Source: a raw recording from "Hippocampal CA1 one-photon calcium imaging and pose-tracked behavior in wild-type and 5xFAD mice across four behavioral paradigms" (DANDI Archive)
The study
A collection of one-photon miniscope recordings from hippocampal CA1 of freely moving mice in three open-field paradigms and a contextual fear task, made for asking how CA1 cells represent place, movement, objects and context across days, genotypes and treatments. Some other recordings involve 5xFAD mice, saline or MK-801.

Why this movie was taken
One recording of many, not chosen for what it shows. A wild-type male, 7 months old, explores a round 98 cm arena with black floor stripes of different widths (first of two sessions). Dorsal CA1 is viewed through a GRIN lens; GCaMP6s (AAV, CAG promoter) brightens as calcium rises in active neurons. Left: fluorescence, fixed contrast. Right: local dF/F above each pixel's 30th percentile, diffuse background removed, black 0 to white +34.9%; field-wide changes show only on the left. Each of 169 frames averages 7 raw frames (about 0.35 s apart; 59.52 s, starting 418 s into the session). Pixels 2.53 µm. Rigid motion correction; no bleaching correction; lossy compression. The animal is not shown. Scored: rearing 0.5-2.1, 19.2-19.8, 25.0-26.4, 27.1-28.0, 29.4-30.7 s; wide stripe 6.0-6.6 s; narrow stripe 20.2-21.9 s. Mean speed per 2 s bin ranges from 1 to 22 cm/s.

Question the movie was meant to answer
Which CA1 cells change calcium, when and where in the field, and does this relate to the mouse's position, movement or rearing?

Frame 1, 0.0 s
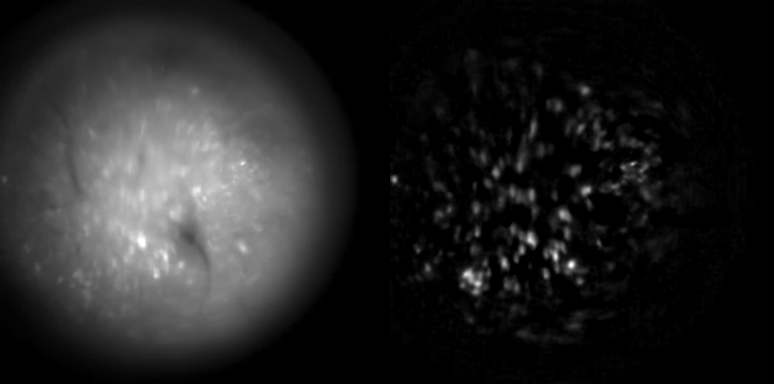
Dorsal CA1 is being viewed from above through the lens. Its pyramidal cells pack into a thin sheet of somata, mixed with sparser interneurons; because CAG is not cell-type specific, GCaMP6s may report both. When a pyramidal cell fires a burst, calcium enters through voltage-gated channels and GCaMP6s brightens, then fades over a second or more, so each signal outlasts its spikes. In other work, many CA1 pyramidal cells fire in particular places, and a changing subset is active as the animal moves. Here the question is whether such subsets track the mouse's stripe crossings, running or rearing.

At this moment, with the mouse almost still by the wall and just before the first scored rear, activity is spread over many cells at graded levels. Dozens of soma-sized spots sit modestly above their own baseline, and only a few are strong, including one compact cell and a tight cluster near the lower-left margin of the active area. That cluster could be several neighbouring cells or one cell's soma and dendrites. Elongated streaks are probably processes or cells seen obliquely or through lens aberration. Dark curved lines in the fluorescence are blood vessels, which absorb light and hide the tissue beneath. One frame cannot show which cells are responding to behaviour.

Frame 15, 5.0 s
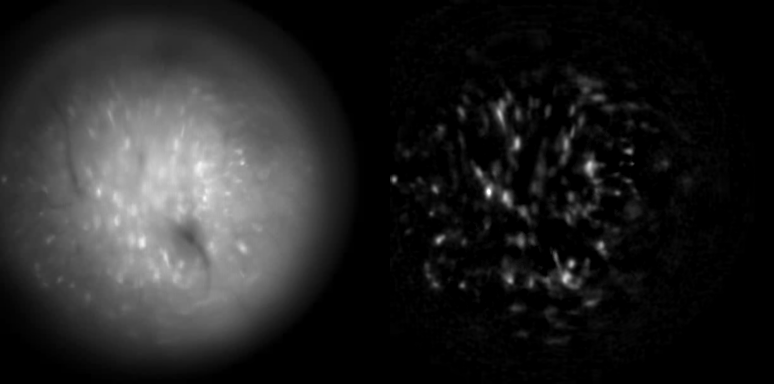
CA1 changes which cells are active, and its overall brightness shifts too. Field-wide fluorescence falls about 5% by 1.4 s, while the mouse rears almost on the spot, then climbs about 7% by 5.0 s as it leaves the wall at 2.1 s and runs at 15–22 cm/s. Summed activity of cells and neuropil could do this, though a global optical change could add to it. The lower-left cluster fades steadily through the rear, while cells beside the lower vessel brighten from about 1.8 to 2.5 s, spanning its end. Bleaching cannot explain cells that rise as others fall.

The larger turnover comes between 3.2 and 4.3 s, more than a second after the rear ends. A compact cell left of centre and a star-shaped source right of centre brighten, along with elongated streaks toward the upper margin. By 5.0 s the first has dimmed somewhat beside newly bright neighbours. Many CA1 cells are place-tuned, and the mouse is now crossing the centre zone, so it is probably entering new locations, though speed could contribute. The wide-stripe crossing has not begun, so crossing it cannot be the cause.

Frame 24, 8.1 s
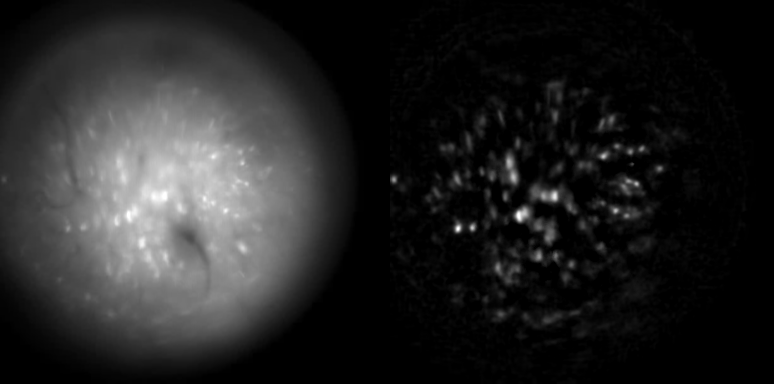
CA1 hands activity to another set of cells around the wide-stripe crossing, in steps rather than as one volley. A central group is already brightening at 5.7 s, before the crossing begins, and resolves into two compact spots by 6.4 s. Between 6.4 and 7.1 s, around the end of the crossing, a cell to their lower left surges and an isolated cell farther left switches on; the latter's close neighbour joins only at 8.1 s. Meanwhile the star-shaped source and upper streaks fade, as does the process-and-soma structure below the vessel.

The staggered onsets suggest bursts in cells with different, overlapping tuning, probably place fields met in turn as the mouse moves. The late cells could instead respond to the stripe, but one crossing cannot separate stripe, location and speed. The small spots at the right strengthen together by 7.8–8.1 s, so shared input or a slight focus change could explain them. The haze around the central pair probably includes out-of-focus cells or dendrites.

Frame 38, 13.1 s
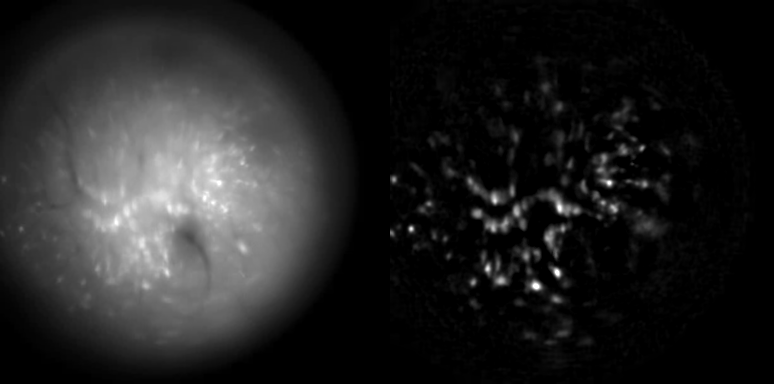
CA1 settles into a slowly changing pattern as the mouse returns to the wall at 10.3 s and nearly stops after 12 s. From 10.6 s, an arc takes shape where the central pair had been. A second curve joins it to the left by 12.4 s and another just below by 13.1 s, forming scalloped ribbons. In raw fluorescence these are strings of soma-sized beads, and only the left end meets a vessel, so neighbouring cells active along a curved part of the cell layer are a good explanation. A small depth or tissue shift remains possible, but the lower vessel's outline keeps its sharpness. Meanwhile the upper streaks weaken, and field-wide fluorescence falls about 8% from its 11.0 s peak to 12.4 s as movement stops. The central "pair" may be part of this string rather than two isolated cells.

The compact spots below centre are the clearest bursts. One is bright at 9.9 s and fades over about two seconds, as GCaMP6s would after a burst, while two others are strong by 12.4 s and persist. No rear or stripe crossing is scored here, and with mean speed 6–8 cm/s and then 1 cm/s, running cannot drive the latest rises.

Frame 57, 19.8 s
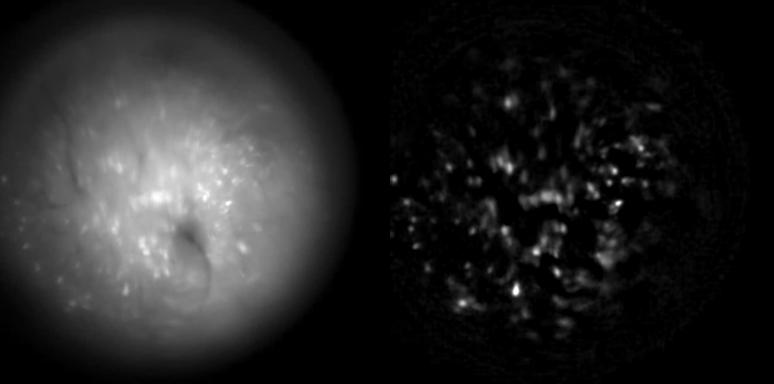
CA1 cells fire one after another although the mouse is almost still by the wall, at 1–2 cm/s until 18 s, so these bursts are not place fields met in turn. In other work, CA1 cells keep encoding location during immobility (PMC13400744), and ripple-linked or arousal-linked firing is also possible. A cell at the left end of the ribbons surges by 14.2 s, peaks at 14.5–15.2 s and is only about half as bright by 18.8 s, slow enough to suggest continued firing as well as GCaMP6s decay. A second cell, below the central arc, flares by 14.5 s, as one of the earlier pair below centre fades; the other halves by 15.9 s, then recovers by 17.0 s. The left ribbons break up while the arc persists, so the ribbons are not one unit and probably include some real cells.

A cell below centre brightens from about 18 s and is strong by 18.4–18.8 s, before the rear begins at 19.2 s, so rearing cannot have triggered it; the mouse sets off at about this time. By 19.8 s, as the rear ends, field-wide fluorescence has risen about 7% from 18.8 s and hazy patches strengthen. The mouse is now moving at about 20 cm/s, so locomotion is as likely a cause as rearing, through summed cell and neuropil activity or tissue shift.

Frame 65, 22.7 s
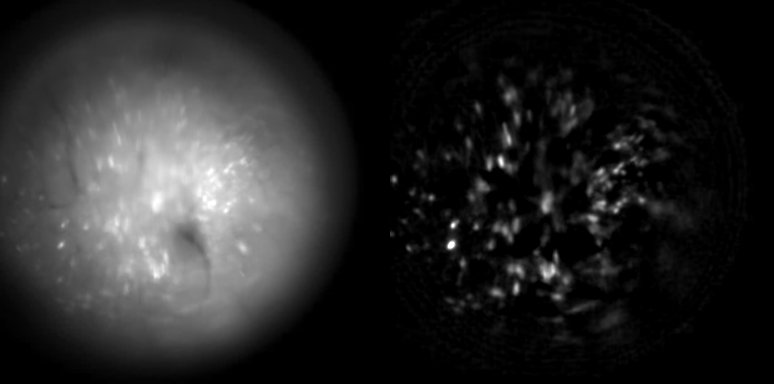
CA1 changes its active set quickly as the mouse moves on at about 12 cm/s, and field-wide fluorescence climbs a further 6% by 22.7 s. Between 20.2 and 20.9 s, just after the rear, the central arc shrinks and is replaced by an upright spot, while streaks toward the upper margin sharpen and the cluster of small spots at the right strengthens. Overlapping cells switching on and off would change such composite shapes, and so would tissue shifting in depth. The lower vessel's outline softens only slightly, less than a one-pixel blur would cause, so a large focus change is unlikely.

A cell up and left of centre is already brightening by 19.8 s, before the narrow-stripe crossing starts at 20.2 s, so the stripe cannot have started it. It stays strong to about 22 s and then declines slowly. The cell that led the rear declines by 20.9 s, and a group beside the lower vessel strengthens by 21.3–21.6 s. After the crossing ends, a cell at the left switches on by 22.3 s, its neighbour reaching full strength at 22.7 s. This sequence fits place fields met in turn, but one crossing cannot separate stripe from location or speed.

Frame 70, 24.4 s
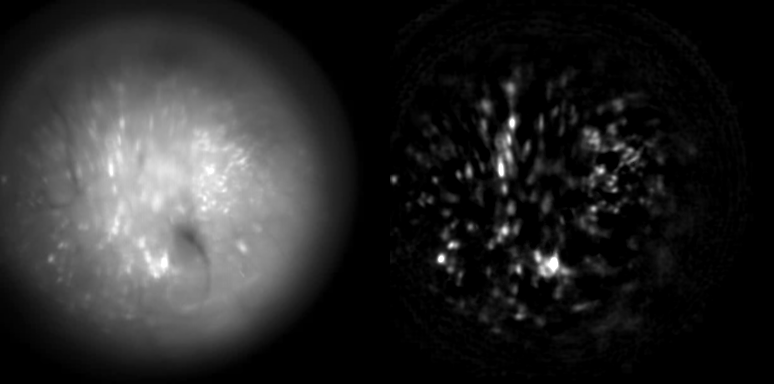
CA1 recruits many cells at once as the mouse keeps moving along the wall at 12–14 cm/s. At 23.0 s roughly 8% of the compact sources begin to brighten within one 0.35 s step, and field-wide fluorescence stays high at about 150. Up and left of centre, a column of elongated sources strengthens from 23.0 s and stays bright from 23.4–23.7 s, while the central upright spot fades. Several cells could be active there, seen overlapping through the lens. The group beside the lower vessel intensifies unevenly from 23.0 s, its right limb leading, which suggests more than one active source.

Activity also passes between close neighbours at the left of the field. The upper cell of the left pair fades quickly after 22.7 s and the lower more slowly, losing about a third by 24.4 s. A third cell, just below and to its left, switches on at 24.1 s and is strong by 24.4 s. The fading cells stay visible in place, so this is a new source rather than a tissue shift, and it fits successive bursts, perhaps from differently tuned place cells.

No rear or stripe crossing is scored here, so location or speed could be involved.

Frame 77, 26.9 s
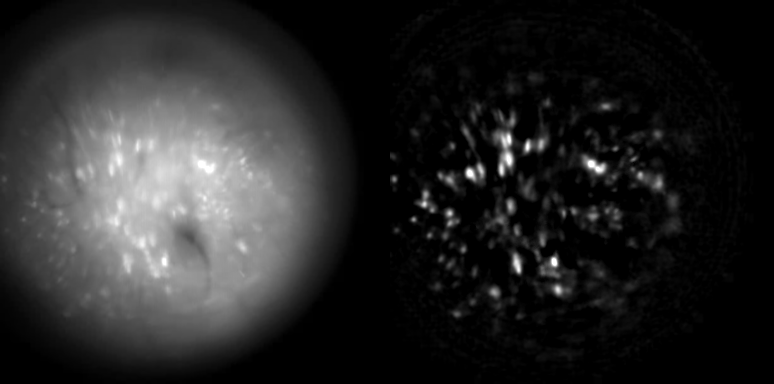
CA1 swaps much of its active set around this rear, but the first change precedes it. One compact cell in the right-hand cluster begins to rise by 24.4 s and is bright by 24.8 s, just before the rear starts at 25.0 s, so rearing cannot have triggered it; a close neighbour joins by 26.2 s, and both stay bright after the rear. Meanwhile, the third left-hand cell fades over about a second, consistent with GCaMP6s decay. Beside the lower vessel, the surrounding tissue dims more than one persistent compact source, supporting several sources there.

The larger change falls between 25.5 and 26.2 s, late in the rear. A pair left of the upper column, part of the column itself and an elongated source below centre strengthen, while the fine mesh at the right weakens. Rearing or location could recruit such cells. A shift in depth could also reshape them, but the lower vessel and a steadily bright spot keep their sharpness, so it would have to be small. A thin line above the left pair could be a dendrite or the edge of a nearby vessel. Most new sources persist at 26.9 s, between rears.

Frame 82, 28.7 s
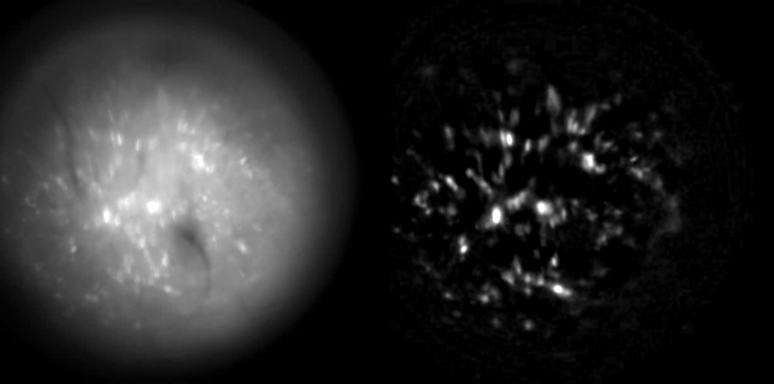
CA1 recruits new cells around this short rear while several earlier ones fade. A source near the lower margin is already rising by 26.9 s and bright by 27.3 s, about as the rear begins. A rounded source at the centre switches on by 27.6 s, about half a second into the rear, and is strong at 28.7 s. A compact cell to its left surges between 28.0 and 28.3 s, just as the rear ends or after. The two central sources also stand out in the raw fluorescence, and their staggered onsets fit separate bursts. The central source is blurrier, so it could be a deeper cell or several overlapping ones. Because all three stay bright after the rear, GCaMP6s decay or continued firing could be involved; the mouse slows from 17 to 4 cm/s at about 28 s, so stopping is another possible correlate.

The lower column, the elongated source below centre and one neighbour in the right-hand cluster fade more gradually. The left pair stretches into a slanted streak by 27.6 s, a band forms between the two new sources by 28.3 s, and upper streaks strengthen as the right-hand mesh weakens. These shape changes could reflect overlapping cells turning over or a small depth shift; the lower vessel keeps its sharpness. Rearing-related recruitment remains unproven.

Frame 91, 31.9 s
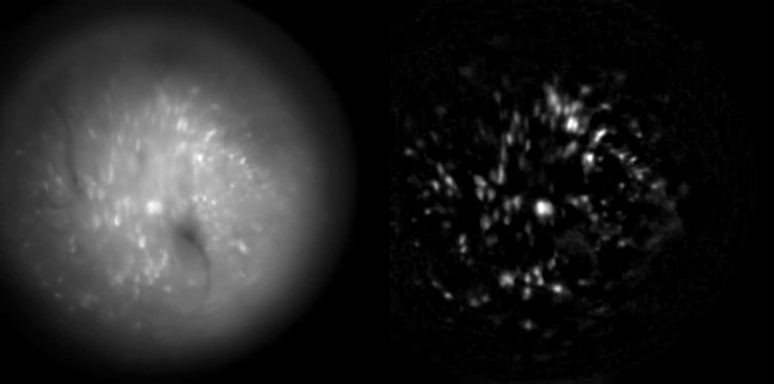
CA1 reshapes its active set during this rear and shows a convincing renewed burst just after it, all while the mouse hardly travels (3–4 cm/s, by the wall). Between 29.1 and 30.5 s, spanning most of the rear, the slanted streak at left becomes a lobed cluster, the central band breaks into small spots, and the right-hand mesh sharpens. Tissue moving through focus could do this, but the lower vessel and a steadily bright spot stay equally sharp, so neighbouring cells rising and falling at different times are at least as likely. The compact cell left of centre fades over the same period, consistent with GCaMP6s decay.

The rounded central source dims by 30.5–30.8 s, then rebrightens at 31.2 s, after the rear ends at 30.7 s, and stays strong at 31.9 s. Its neighbours keep their shapes to 31.2 s, so renewed firing is more likely than refocusing. A source toward the upper margin then surges by 31.9 s as the upper-left column dims. Because the mouse is almost stationary, entry into a new place is an unlikely cause; posture, looking around or firing during immobility fit better.

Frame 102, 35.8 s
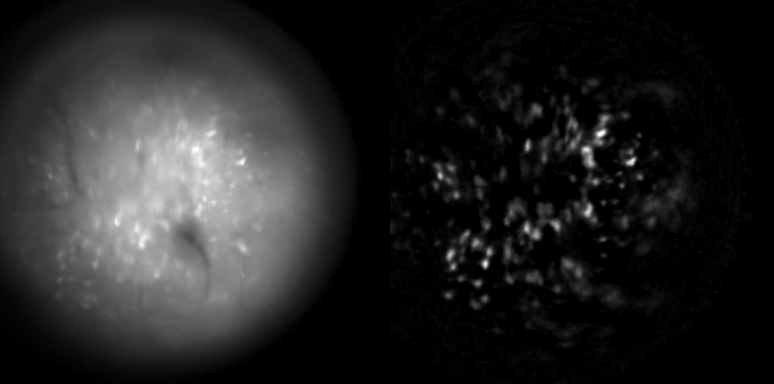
CA1 first passes activity between cells while the mouse is still (3 cm/s), then changes quickly as it sets off. The rounded central source fades gradually from 31.9 s while staying in place, as expected of GCaMP6s decay after firing. As it dims it looks two-lobed by 34.0 s, which favours overlapping cells over one large soma. A cell just below the bright upper source rises weakly at 32.2–32.6 s and fades; both then brighten together at 33.7–34.0 s. Near-synchronous firing of neighbours in a stationary mouse could be ripple-linked, but nothing here reports ripples. Another cell at the right of centre, above the vessel, builds to a peak near 35.1 s.

From 34.4 to 35.8 s the change is faster and wider. A lower-left group appears, new spots emerge below the centre, the upper sources stretch into streaks, and field-wide fluorescence rises about 9% from 34.0 s. The mouse now moves at about 11 cm/s and enters the centre zone at 34.8 s, so new place fields and movement-related population activity are likely contributors. A depth shift is possible but unsupported, because the lower vessel and a steadily bright spot stay as sharp as before. No rear is scored, so this kind of change is not specific to rearing.

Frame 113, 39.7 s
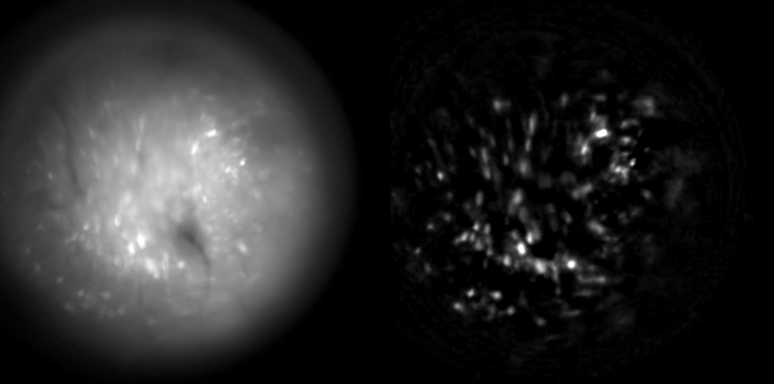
CA1 moves activity from one set of cells to others as the mouse keeps moving at 11–14 cm/s, reaching the wall at 36.7 s. Two adjoining upper sources are both strong at 36.5 s, but only the lower stays bright to 39.7 s as the other fades by about half within a second or so. This favours two cells with different firing over one larger unit, although the fading part could be a dendrite. The lower-left group peaks at about 36.5–37.2 s and then declines unevenly. Beside the lower vessel, a blurred patch becomes a compact spot between 37.2 and 38.3 s and stays strong, so a cell there is probably firing as the haze around it fades.

The clearest late burst is in a cell to its left, faintly visible at 38.3–39.0 s and bright by 39.3–39.7 s without moving. A band of sources between the two strengthens from 39.0 s. Meanwhile, a forked upper streak rises and fades, and the right-hand mesh sharpens. Small depth movements could contribute, but the vessel outlines show no clear refocusing. With no rear or stripe crossing scored, location or speed remain possible drivers.

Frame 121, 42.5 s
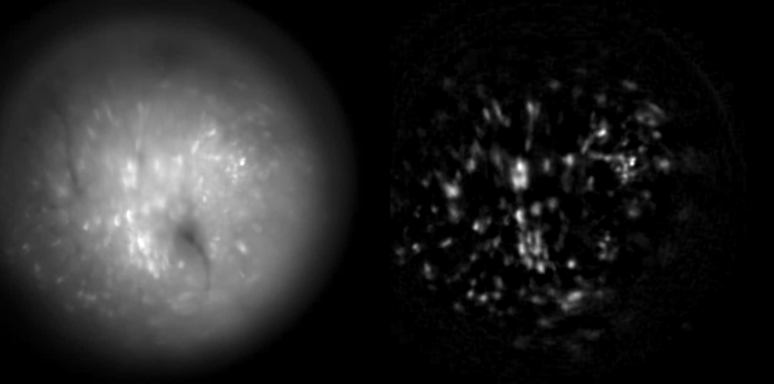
CA1 continues the firing around the lower vessel as the mouse moves at 10–17 cm/s, entering the centre zone at 40.8 s. The bright cell left of the vessel stays strong, and a source in the neighbouring band surges at 40.0 s, so at least two units are active. By 40.7 s they sit on a ring around a dark gap, which could be several cells around a small vessel. The ring persists to 41.5 s, then gives way to thin parallel streaks by 42.2 s. Its two brightest sources fade in place over this time, so unequal GCaMP6s decay that leaves dimmer neighbours visible could explain the new shape; a small depth shift could add to it, though the lower vessel's outline stays sharp. The compact spot beside the vessel fades gradually in place, as expected after a burst.

Up and left of centre, a spot brightens by 40.7 s and weakens, then a broader patch just below it strengthens at 42.2–42.5 s, also in raw fluorescence. New firing there is likely. A fine line, perhaps a process or vessel edge, sharpens toward the right-hand cluster at the same time. No rear or stripe crossing is scored, so neither explains these changes.

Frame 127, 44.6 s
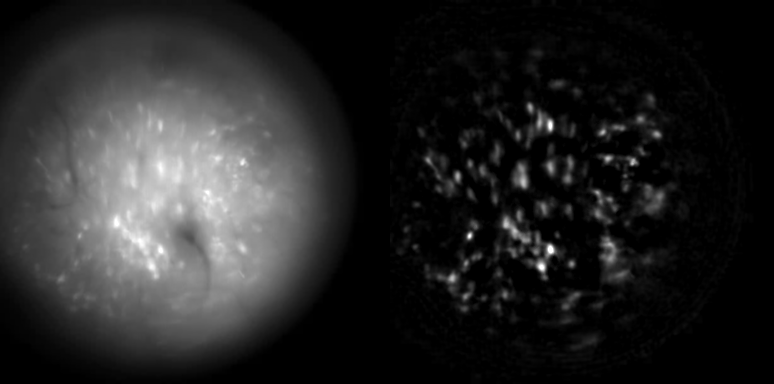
CA1 fires in at least two steps here, the second as the mouse reaches the wall at 43.3 s and slows from 17 to 4 cm/s at about 44 s. A cell up and left of centre surges by 42.9 s, stays strong at 43.2 s and fades by about 44.3 s. The broad patch beside it declines slowly in the same place, which supports real firing there. The line toward the right-hand cluster also brightens until 43.2 s, then dims in place; a calcium signal in a process is possible, though refocusing could do the same.

The second step runs from 43.9 to 44.6 s. Two compact sources beside the lower vessel and one near the upper margin become bright, probably reporting new bursts. Meanwhile, the parallel streaks beside the vessel merge into a slanted band, and haze spreads in the tissue to the right of it. Out-of-focus cells or neuropil could produce that haze; the vessel outlines and a steadily bright spot do not soften, so a general depth shift is not evident. No rear or stripe crossing is scored, leaving location or the change in speed as possible drivers.

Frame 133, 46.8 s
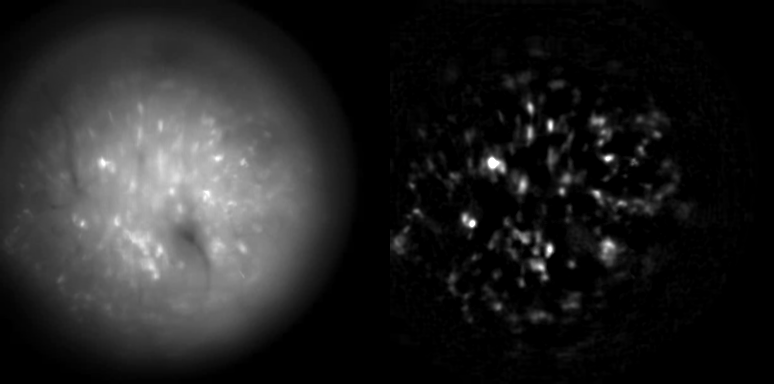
CA1 fires in a clear sequence on the left of the field while the mouse comes almost to rest by the wall (4, then 2 cm/s), and these are among the most convincing cellular bursts so far. A compact cell switches on by 45.0 s just above one already lit, which then dims. A close neighbour to its left joins by 46.1 s, and both are still bright at 46.8 s. They lie about 40 µm from the left pair that fired around 22.7 s, so they are probably different cells.

A cell up and left of centre is rising at 45.7 s, surges by 46.1 s and stays strong, standing out in raw fluorescence too. Because the left pair holds its position and shape throughout, new firing explains these staggered onsets better than refocusing. With so little movement, place fields met in turn are unlikely; firing tied to this one place, to stopping or to immobility fits better. Meanwhile, the slanted band beside the lower vessel fades, as do the broad central patch and the right-hand haze, and field-wide fluorescence falls about 7%. GCaMP6s decay and lower population activity fit. No rear or stripe crossing is scored.

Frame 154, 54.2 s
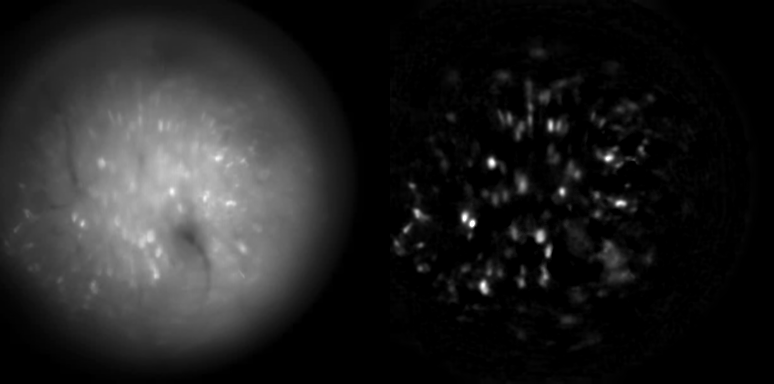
CA1 keeps one small set of cells active and re-fires some of them while the mouse stays almost still by the wall (1–4 cm/s). The overall pattern changes slowly and field-wide fluorescence sinks to a low plateau by 48.5 s, about 8% below 46.8 s, consistent with less population activity during rest. Both cells of the left pair fade by 49.2 s. The upper one rebrightens at 50.0 s and the lower overtakes it by 51.0 s; this swap in place supports two separate cells. The strong cell up and left of centre dims by 49.6 s and rebrightens at 50.3–51.7 s, when a small neighbour also lights up, then declines. The pair returns together at 53.9 s without the cell up and left of centre, so a shared optical change does not explain it. Renewed bursts are likely, perhaps because the mouse lingers in these cells' place fields; in other work CA1 cells encode location during immobility (PMC13400744).

New firing is clearest in a lower-left cell that appears by 53.1 s and strengthens by 54.2 s, and in a source below centre that flickers at 50.3 s and then builds from 52.4 to 53.5 s. Meanwhile, the compact patch to the right of the lower vessel spreads into haze and fine processes appear at the far left. No rear or stripe crossing is scored.

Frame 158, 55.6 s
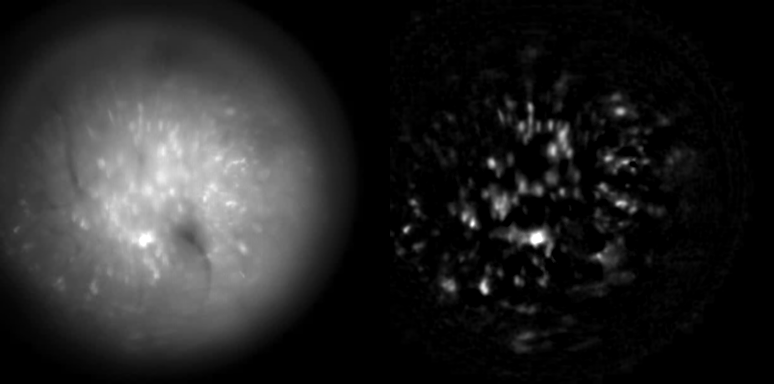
CA1 produces a strong cellular burst beside the lower vessel, set within a broader rise across the central tissue. The mouse is still slow (about 4 cm/s) but has entered the centre zone at 54.7 s. A source just left of the vessel, probably the one that built up from 52.4 to 53.5 s, changes little to 54.9 s, then spreads and surges by 55.3–55.6 s to become the brightest in the field, in raw fluorescence too. It stays in place, so firing is the likeliest cause. The tapering band to its left could be a dendrite, but it takes in a fainter source already visible at 54.2 s, so a neighbouring cell probably contributes.

The left pair and the cell up and left of centre fade, consistent with GCaMP6s decay. Meanwhile, blurred groups strengthen right of the upper column and left of centre, field-wide fluorescence rises about 11%, and several sources switch on in the same step at 55.6 s. This resembles 34.4–35.8 s, when the mouse also set off into the centre zone, and suggests a population response to starting to move or to the new place. A depth shift may contribute, but the lower vessel keeps its sharpness. No rear or stripe crossing is scored.

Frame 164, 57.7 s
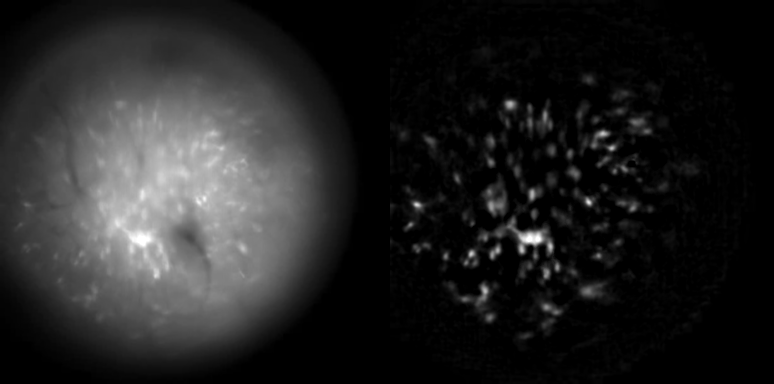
CA1 keeps strong activity beside the lower vessel, and more of the structure carrying it becomes visible as the mouse returns to the wall at 56.4 s (about 8 cm/s). The brightest source stays lit for about two seconds, but from 56.7 s its rounded shape widens into a lobed bar with short downward projections, and by 57.0–57.4 s a forked line extends from its upper left. Neighbouring cells joining in, or calcium spreading into dendrites, could produce this. Fine processes at the far left form a star shape by 57.4–57.7 s, so refocusing is possible too, though the lower vessel and a steadily bright spot keep their sharpness. The strong source may therefore be several neighbouring cells, or one cell with dendrites. Branching alone does not identify an interneuron or glial cell, though CAG could label either.

Central groups dim and the patch left of centre becomes looser, as decay in several overlapping cells would produce. The lower-left cell fades from 56.3 s, consistent with GCaMP6s decay. A compact source above the vessel, to its right, switches on at 57.0 s and is strong by 57.4 s, a better candidate for new firing. No rear or stripe crossing is scored.

